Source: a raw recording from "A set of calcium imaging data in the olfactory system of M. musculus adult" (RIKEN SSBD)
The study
In vivo two-photon GCaMP imaging at several stages of the adult mouse olfactory system (sensory neuron cell bodies, their axon terminals in glomeruli, mitral/tufted cells), comparing activity during nasal airflow and during odors at several dilutions.

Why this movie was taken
It is one of many odor recordings, probably one trial of a guaiacol series in one field of view (read from the file name). The mouse is tracheotomized, with artificial sniffing, one cycle per 0.6 s (inferred). GCaMP3 (brighter when calcium rises) is in mitral/tufted cells; that these are dendrites in glomeruli is inferred. Odor: guaiacol 1:1000 (inferred from the label), for 12 s; onset about 55 s is inferred, not recorded. Both panels show the same 410 x 24 µm strip. Top: fluorescence, gray. Bottom: dF/F against the 48-53 s mean, blurred 4 µm: black no change, red +30%, yellow +80%, white +150% or more, blue -25%, cyan -50%. Each frame averages 3 scans, 0.104 s apart, covering 48.0-75.8 s of 81 s. Motion and bleaching are not corrected and detector offset is not subtracted, so drift can mimic signal and percentages are approximate.

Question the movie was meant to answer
Does fluorescence in this strip change around the odor period or with the sniff cycle, and if so where, when and in which direction?

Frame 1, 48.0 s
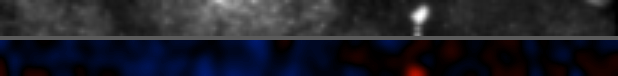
Mitral and tufted cells, the output neurons of the olfactory bulb, carry the GCaMP3 here. Each typically sends an apical dendrite into one glomerulus, where its tuft receives glutamate from sensory axons that share one odorant receptor, while periglomerular and short-axon cells inhibit it. Excitation should therefore raise dendritic calcium and brighten GCaMP3, whereas inhibition could dim it if resting calcium is high enough. In other work, many sensory neurons also respond to airflow itself, so artificial sniffing may drive the bulb rhythmically even without odor. The trial asks what guaiacol, expected about 7 s from now, adds to that.

The broad, mottled patches, the larger about 130 µm across, are probably tufts filling one or more glomeruli, separated by dimmer neuropil. The compact bright body, roughly 10 µm wide with a thin stalk, is probably a tufted-cell soma and its process.

The system is in its pre-odor state. The larger patch sits slightly below its own baseline mean, which could be a low point in the airflow cycle, but one frame cannot separate that from drift. The stalk reads higher, yet a small tissue shift at so sharp an edge would do the same.

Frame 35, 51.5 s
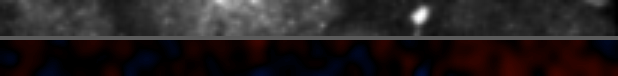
The mitral and tufted cells are between odors but not silent: the tufts of the larger patch pulse with the artificial sniff. GCaMP3 there swings from about 10% below baseline to 10% above it and back every 0.6 s, core and dim flank together, for about six cycles of nearly constant size. The first low reading was therefore one trough of a steady rhythm, with no sustained rise or fall. In other work, olfactory sensory neurons respond to nasal pressure as well as to odor (PMC8007577), so each sniff probably releases a little glutamate here without any odorant.

The airflow drive is selective. The smaller patch and the dim neuropil beyond the putative soma show only slow wandering of a few percent, with at most a trace of the rhythm. The smaller patch brightens by 6-7% at 49.6-49.8 s and loses most of that within about 0.3 s, too little to interpret.

The putative soma stays steady, and its stalk's reading comes and goes, which favors tissue movement over calcium.

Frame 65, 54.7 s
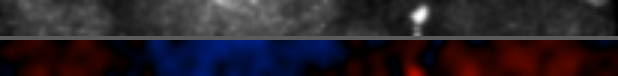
The mitral and tufted dendrites of the larger patch keep following the sniffs, unchanged, as the expected odor onset approaches. GCaMP3 there still swings from about 10% below to 10% above baseline every 0.6 s, with core and dim flank in step, and the dip at 54.7 s is the trough of that cycle. The equal height of successive pulses suggests a stable airflow drive and little adaptation to it over nearly seven seconds. Shared sensory input to one glomerulus would make its tufts move together like this; recurrent excitation and local inhibition may shape the pulse.

The dip cannot be assigned to guaiacol-evoked inhibition, since identical troughs recur throughout the pre-odor period. The smaller patch rises to about 8% at 54.5 s and is already falling again. The neuropil beyond the soma reaches about 7% at 54.7 s, barely above its earlier flicker, so whether either begins an odor response needs confirmation.

The putative soma holds steady, and its stalk's rise is probably again movement.

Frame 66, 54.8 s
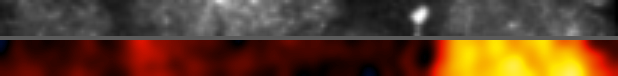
The mitral and tufted dendrites beyond the putative soma are abruptly excited: within about 0.1 s, GCaMP3 there climbs from a faint rise to roughly 75% above baseline. The calcium rise fills a region about 100 µm wide with a sharp edge beside the soma, and the mottled tuft texture stands out. I called this dim neuropil; it is more likely a glomerulus with low resting calcium. Sensory axons are probably releasing glutamate synchronously, depolarizing the tufts and opening calcium channels and NMDA receptors.

The timing fits guaiacol's first inhalation, although odor onset is only inferred. An airflow response alone is less likely, as this region never exceeded about 7% during the preceding sniffs.

The larger patch turns up from its trough on its usual sniff schedule, but its dim flank already averages about 20% above baseline, more than the roughly 10% airflow peaks, so odor drive probably adds to the pulse there. Its core reaches only about 8%, an ordinary airflow value so far. The smaller patch and soma barely change, so strong excitation is confined to one glomerulus so far. Whether it lasts is unknown.

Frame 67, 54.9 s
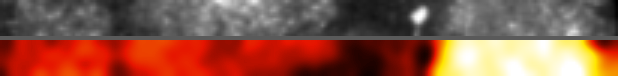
The excitation now spreads to other glomeruli while the first one keeps climbing. In the tufts beyond the putative soma, GCaMP3 rises from about 80% to roughly 130-150% above baseline within 0.1 s, so calcium is still entering faster than it is cleared. The smaller patch, nearly flat a moment ago, jumps to about 30%, and the larger patch reaches a similar level, still highest in its dim flank.

The soma and the dim gap beside it change much less, and the distant smaller patch responds more than this nearby gap. Scattered light or a field-wide brightness shift is therefore unlikely. Separate tufts are probably receiving sensory input within the same inhalation. The first glomerulus's receptor may be more sensitive to guaiacol, which would explain an earlier, larger response, although a weak rise also takes longer to show above noise.

My "glomerulus-selective" reading now looks too narrow: the response is graded across glomeruli. Airflow may contribute to the weaker rises.

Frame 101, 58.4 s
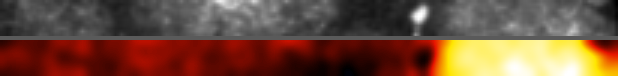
The mitral and tufted tufts respond to each odor-laden inhalation with a calcium pulse, and after the first few sniffs the pulses ride on a falling level. The smaller patch peaks near 50% at 55.1 s and about 70% at 55.6 s, then successive peaks shrink to about 35% by 58.0 s. The larger patch holds peaks near 40% until 56.8 s and reaches about 30% by 58.0 s. The glomerulus beyond the soma exceeds 150% for about 2.5 s, then by 58.3 s swings between about 90 and 140%. The low readings in between are sniff troughs: at 58.4 s the smaller patch is near a trough at about 14%, while its latest peak still reached 34%.

The falling peaks, although guaiacol should still be flowing, suggest receptor adaptation, reduced transmitter release or growing glomerular inhibition. In anesthetized mice, habituation of mitral and tufted glomerular signals after prolonged odor was traced mainly to weaker peripheral input (PMC4585128), which favors the first. The strong glomerulus may last longer because its sensory neurons are more strongly activated.

The putative soma stays nearly flat, so it may belong to an unresponsive glomerulus, or its bright GCaMP3 may report poorly.

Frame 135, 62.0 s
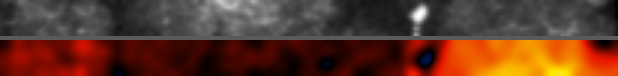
The strongly driven glomerulus keeps firing a pulse with every sniff, but both its peaks and its floors sink while guaiacol should still be present. GCaMP3 peaks in its mitral and tufted tufts fall smoothly from nearly 140% above baseline at 58.5 s to about 95% at 61.5 s, and the troughs from about 85-90% to 55%. A gradual decline over six sniffs fits receptor adaptation, weaker transmitter release or growing inhibition, which this recording cannot separate.

The other tufts follow different courses. The smaller patch neither adapts further nor recovers much: its troughs stay near 15% and its peaks near 35-40%. The larger patch declines slowly, from peaks of about 25% to 20-23% and from troughs of about 5% to nearly baseline. The fading is therefore not a common loss of indicator or focus, and a glomerulus-specific balance of sensory drive and inhibition could explain the contrast.

The putative soma's apparent dip hugs one edge, with a rise opposite beside its stalk, favoring a small tissue shift over inhibition.

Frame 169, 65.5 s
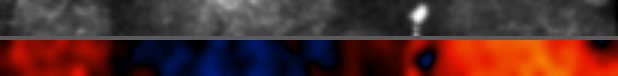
The mitral and tufted dendrites of the larger patch lose their odor-evoked elevation and return to roughly their pre-odor rhythm while guaiacol should still be flowing. GCaMP3 peaks there fall from about 20% to 10% above baseline, and the troughs slip from baseline to 6-7% below, so the average over a sniff drops from about 10% almost to zero. The dip at 65.4-65.5 s is such a trough rather than sustained inhibition. The swing remains about as large as before odor, suggesting that airflow still drives these tufts after the guaiacol component has faded or been cancelled by local inhibition.

The smaller patch still pulses between about 17% and 40-45%, so bleaching or field-wide dimming is unlikely; its input adapts less, or is better sustained.

The strong glomerulus steadies, with peaks of 80-90% and troughs of 40-47%. Its decline has slowed, so each inhalation still brings a sizeable sensory drive.

The putative soma's paired edge signals persist, consistent with a lasting small displacement.

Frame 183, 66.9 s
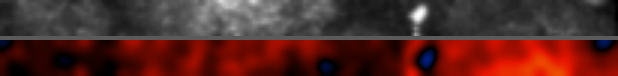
The mitral and tufted cells follow two more odor-driven sniffs, and then the pulse fails in two of the three tuft regions. In the strong glomerulus, GCaMP3 climbs from about 40% to 80% above baseline at 65.7 s, falls to nearly 35% and regrows to about 80% at 66.3 s. The smaller patch swings between about 18% and 42%, peaking roughly 0.1 s later, as each inhalation probably releases a pulse of sensory glutamate. The larger patch swings from about 7% below to 8-10% above baseline, while the gap beside the soma stays flat.

The next peak in the strong glomerulus would fall near 66.9 s. Instead it keeps sinking, to about 27%, and the smaller patch drops to about 5%. The larger patch nevertheless pulses on schedule, to about 15%, slightly higher than its recent peaks. Guaiacol drive has therefore probably just ended, close to the inferred 67 s offset, while airflow still excites the larger patch, perhaps released from some odor-evoked inhibition.

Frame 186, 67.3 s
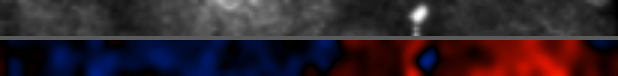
The smaller patch's mitral and tufted tufts miss their next sniff pulse: a peak was due near 67.0 s, but GCaMP3 slides from about 5% above baseline to 4% below it. The strong glomerulus likewise decays without a pulse, from about 27% to 15%. Losing the rhythm together, while the sniffs evidently continue, indicates that guaiacol drive has stopped in both.

The larger patch completes an ordinary cycle at the same time, falling from about 15% above baseline to 4-6% below it within 0.3 s. Its swing resembles the pre-odor one, supporting airflow as its main drive now. The gap beside the soma stays slightly positive, so a field-wide dimming is unlikely.

The strong glomerulus keeps more calcium in its far portion, about 20%, than nearest the soma, about 10%. Slow clearance after a long, strong response probably explains the residue, and its tufts may be unequally loaded, or two glomeruli may lie here.

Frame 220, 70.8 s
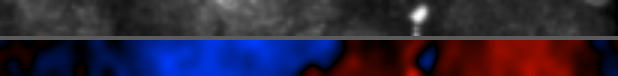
The strong glomerulus falls almost silent after the odor and then resumes pulsing. GCaMP3 in its mitral and tufted tufts stays at 10-16% above baseline, nearly without rhythm, until about 68.0 s, then rises to about 23-26% at each sniff, with troughs near 10%. Renewed pulses need new calcium entry, so slow clearance alone cannot explain them. Before odor this glomerulus hardly followed airflow, so its inputs or its circuit have changed; traces of guaiacol at each inhalation could contribute, although simple wash-out would not explain why the pulses almost vanish first.

The larger patch sinks over the same period. In its core, sniff peaks fall from about 8% above baseline to 13% below, and troughs to nearly 20% below, while the swing shrinks to about a third of its pre-odor size. The flank falls less and keeps more of its rhythm. A lower level with a smaller pulse suggests weakened excitatory drive; in other work, suppression of these cells nearly always accompanied reduced glutamate input (PMC8059884). Lingering inhibition remains possible.

The smaller patch stays only about 5% down, and the gap beside the soma slightly up, so bleaching is unlikely.

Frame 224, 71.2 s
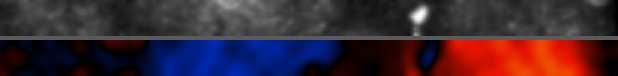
The strongly driven glomerulus produces its largest pulse since the odor ended. GCaMP3 in its mitral and tufted tufts bottoms at about 7-9% above baseline at 70.9-71.0 s, then jumps to about 24% at 71.1 s and 31% at 71.2 s, somewhat higher in the far portion. So abrupt a rise, on the sniff schedule, requires new calcium entry, probably because an inhalation releases sensory glutamate here.

The source of that drive is open. Guaiacol lingering in the mucus or tubing could supply it. Airflow is another candidate: this glomerulus hardly followed airflow before odor, but recovery from a strong response might have left its tufts more excitable. A later odor offset is unlikely, since this region and the smaller patch had already lost their odor pulses near 67 s. Both sides of the glomerulus rise together, favoring shared input unequally distributed over two independent glomeruli.

The larger patch's core recovers only from about 20% to 13% below baseline, and its dim flank nearly reaches baseline at 71.1 s. Suppression in the core thus persists while a neighboring glomerulus is excited.

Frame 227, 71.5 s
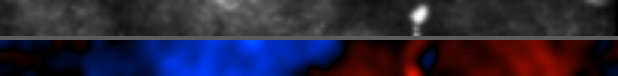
The mitral and tufted cells finish one sniff's response, and their calcium falls as the sensory drive lapses. In the strong glomerulus, GCaMP3 drops from about 30% above baseline to about 10% by 71.5 s, roughly 0.6 s after its previous trough, which fits a single inhalation-driven pulse. Extrusion and buffering clear most of that pulse within about 0.3 s, so lingering excitation probably needs renewal at each sniff. The far portion again keeps slightly more than the side nearest the soma.

The larger patch's core falls in step, from about 13% to 20% below baseline, and its flank from about 8% to 14%. The core therefore stayed below baseline through one whole cycle, peak included, so missed peaks cannot explain the suppression. Lingering glomerular inhibition or weakened airflow drive remains possible.

The smaller patch stays near baseline and the gap beside the soma slightly above it, so the suppression remains local.

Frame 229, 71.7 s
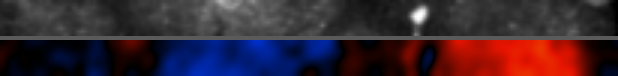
The strongly driven glomerulus is excited again by what is probably the next inhalation. GCaMP3 in its mitral and tufted tufts rises only slightly by 71.6 s, to about 13% above baseline, then jumps to roughly 30% in the far portion and 20-25% nearer the soma by 71.7 s. The jump comes about 0.6 s after the similar one at 71.1 s, as expected if each sniff renews glutamate release from sensory axons. Repetition on the sniff schedule makes a spontaneous burst unlikely, but it cannot tell residual guaiacol from a newly effective airflow drive.

The larger patch recovers in step, its core from about 20% to 13% below baseline, while its border toward the smaller patch turns slightly positive. Its tufts therefore still follow the rhythm from a lowered calcium level, consistent with lingering inhibition or weakened airflow drive. The smaller patch stays near baseline, and the gap beside the soma dims slightly, so field-wide brightening cannot explain these rises.

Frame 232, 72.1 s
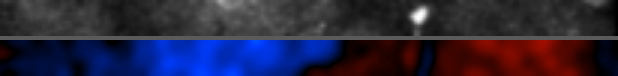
The mitral and tufted cells complete another sniff cycle, with calcium falling once the inhalation's sensory drive lapses. In the strong glomerulus, GCaMP3 holds near 26% above baseline until 71.8 s, then falls to about 12% by 72.1 s, about 0.6 s after the previous trough. This pulse peaked at about 27%, against 31% for the one before, so the drive may be waning, though two cycles cannot establish a trend.

The larger patch sinks in step, its core from about 13% to 20% below baseline and its flank from about 5% to 18%, as its tufts lose the small boost from that inhalation. Its border toward the smaller patch loses its brief positive signal and drops about 7% below baseline, so that rise was part of the sniff response rather than lasting recovery. The smaller patch dips slightly too.

The gap beside the soma stays slightly positive, so field-wide dimming is unlikely. The larger patch's core has now stayed suppressed through a second cycle, still consistent with lingering inhibition or weakened airflow drive.

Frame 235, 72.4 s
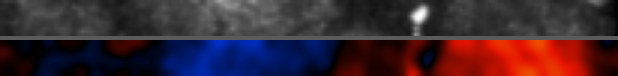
The strongly driven glomerulus responds to another successive sniff, about 5 s after the inferred odor offset. GCaMP3 in its mitral and tufted tufts bottoms near 8% above baseline at 72.2 s, rises to about 15% by 72.3 s, then jumps to nearly 30% at 72.4 s, highest in the far portion. Jumps near 71.1, 71.7 and 72.4 s fit the 0.6 s cycle, so each inhalation probably still triggers glutamate release from sensory axons. This pulse is as large as the last, so any waning of the drive is slow. Residual guaiacol or a newly effective airflow response could supply it.

The larger patch recovers in step, its core from about 19% to 12% below baseline, and its border toward the smaller patch turns slightly positive again. Its tufts probably still receive rhythmic input while held at a lowered calcium level. The gap beside the soma barely changes, arguing against field-wide brightening.

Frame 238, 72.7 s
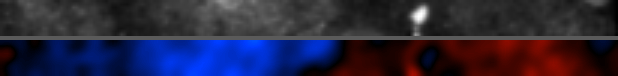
The mitral and tufted cells finish another sniff pulse, and calcium drains from all three tuft regions before the next inhalation. In the strong glomerulus, GCaMP3 falls steadily from nearly 30% above baseline to about 10% by 72.7 s, about 0.6 s after the previous low. This pulse returns close to the earlier floors, so little calcium seems to accumulate between sniffs. GCaMP3 releases calcium slowly, so the underlying fall is probably faster than it looks.

The larger patch sinks in step, its core from about 12% to 20% below baseline, and its border toward the smaller patch loses its brief rise again. The core's troughs have stayed within a few percent of this depth since about 70.2 s, so the suppression has levelled off without recovering. A plateau fits lingering inhibition or weakened airflow drive better than progressive bleaching.

The smaller patch slips to about 7% below baseline, while the gap beside the soma stays slightly positive, which argues against field-wide dimming.

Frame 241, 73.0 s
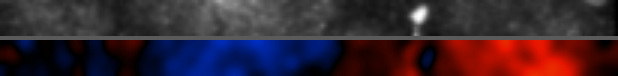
The tufts of the strong glomerulus respond to the next sniff, nearly 6 s after the inferred odor offset. GCaMP3 there stays near 9% above baseline until 72.8 s, rises to about 17% at 72.9 s and 23% by 73.0 s, again highest in the far portion. This is smaller than the three pulses before it, at about 31, 27 and 28%, so the drive that each inhalation brings is probably fading slowly.

The larger patch's core recovers from about 20% to 12% below baseline, and the smaller patch returns to near baseline. The larger patch's border and flank start rising by 72.8 s, one view before the strong glomerulus, as they did in each of the three preceding cycles. A lead of about 0.1 s is thus a repeatable feature of the rhythm. The flank may answer airflow itself, while the strong glomerulus waits for slower sensory transduction or for a different phase of the sniff, but this recording cannot tell which.

The gap beside the soma barely changes, so these rises are not field-wide.

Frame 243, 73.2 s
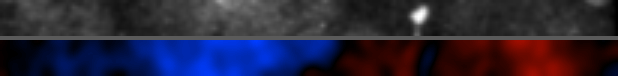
The mitral and tufted cells let the sniff pulse lapse, with calcium falling in all three tuft regions. In the strong glomerulus, GCaMP3 drops from about 23% above baseline to about 14% in the far portion and 7% nearer the soma by 73.2 s. The far tufts may simply start from more calcium, or receive denser sensory input.

The larger patch's core sinks from about 12% to 19% below baseline and its flank to about 15%, and the smaller patch slips to about 5% below. The border between them has already lost its rise by 73.1 s, while the strong glomerulus is still near its peak. It leads on the way down as it did on the way up, which favors a true phase difference over a small signal that merely vanishes sooner.

The gap beside the soma stays about 5% up, so the suppression remains local. Its cause, lingering inhibition or weakened airflow drive, is still unresolved.

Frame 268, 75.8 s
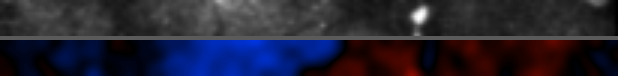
The mitral and tufted cells still follow the sniffs as the movie ends, almost 9 s after the inferred odor offset. In the strong glomerulus, GCaMP3 peaks at about 21% above baseline at 73.6 and 74.2 s and 19% at 74.8 and 75.4 s, with troughs of 4-7%. The pulses have shrunk since 71.2 s but persist, and by 75.8 s the level is no higher than in the gap beside the soma, so little calcium outlasts each inhalation.

The larger patch's core swings from about 20% below baseline to 8-12% below, and its flank touches baseline at its peaks. The rhythm in the core has begun to regrow while its troughs stay deep, a partial recovery at most. The border toward the smaller patch again rises about 0.1 s before the strong glomerulus, as at 74.0 s.

This trial therefore shows airflow rhythm before odor in one patch, graded odor excitation, sniff-locked pulses throughout, and local suppression outlasting the odor. Lingering inhibition and weakened airflow drive remain unseparated.

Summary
Mitral and tufted cells receive glutamate from sensory axons in glomeruli, while local interneurons inhibit them; GCaMP3 reports the resulting calcium, here probably in their apical tufts. Before odor, the larger patch already pulsed about 10% above and below baseline every 0.6 s, probably driven by airflow, while the other regions hardly did. At 54.8 s a dim glomerulus beyond the putative soma jumped to about 75% above baseline and exceeded 150% by 55.1 s; the smaller and larger patches peaked near 70% and 45% by 55.6 s. All three pulsed with each sniff. The strong glomerulus declined to peaks near 80%, the smaller patch held peaks near 40%, and the larger patch lost its odor-evoked rise by about 65 s but kept its airflow rhythm. Adaptation, weaker release or inhibition could explain the declines.

Near 67 s the strong and smaller regions missed a pulse together, marking the end of odor drive. The strong glomerulus was nearly pulseless until 68 s, then pulsed again to 20-30%. The core of the larger patch sank to a plateau, 8-13% below baseline at its peaks and about 20% at its troughs. The putative soma showed no clear response.

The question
Yes to both parts. The odor period brings abrupt brightening at 54.8-54.9 s, strongest beyond the soma and weaker in the other two patches, ending near 67 s. Decreases are clear only afterwards: the core of the larger patch lies below baseline at every sniff phase from about 68.5 s, while the gap beside the soma stays slightly above, arguing against field-wide dimming or bleaching. The rhythm matches the 0.6 s sniff: in the larger patch before, during and after odor, in the smaller patch clearly only during odor, and in the strong glomerulus during and after it. Three other guaiacol trials of the same field show the same sequence. Airflow and odor timing were not recorded, and no odor-free trial was available, so attribution to guaiacol and to airflow rests on timing.

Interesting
1. Suppression outlasts the odor in the larger patch, although it was first excited. It deepens only from about 68 s, and the core's pulse shrinks to roughly a third of its pre-odor size before partly regrowing. That favors weakened airflow drive, and in other work suppression of these cells nearly always accompanied less glutamate input (PMC8059884), but lingering inhibition is not excluded. I am confident of the decrease, not of its cause. Imaging sensory terminals or glutamate in the same glomerulus, odor-free trials and local GABA-receptor block would help.

2. The strong glomerulus almost stops pulsing for about 1 s after the odor, then pulses for at least 7 s more, although it hardly followed airflow before. Small transients just after odor have been put down to incomplete clearance from the nose (PMC6597857), but a pause followed by regrowth fits simple wash-out poorly. Recovery of adapted sensory neurons while traces remain, or an airflow response unmasked by the odor, are alternatives. I am confident of the pattern, not of the explanation. A photoionization detector at the nose, and pausing the artificial sniff, would test it.

3. The dim flank of the larger patch, with its border toward the smaller one, leads the strong glomerulus by about 0.1 s after odor, in this trial and the other three. It also slightly leads its own core, so it may be a separate glomerulus with faster, perhaps airflow-driven, input. I am fairly confident of the lead, not of its cause; faster scans averaged on recorded airflow phase would test it.

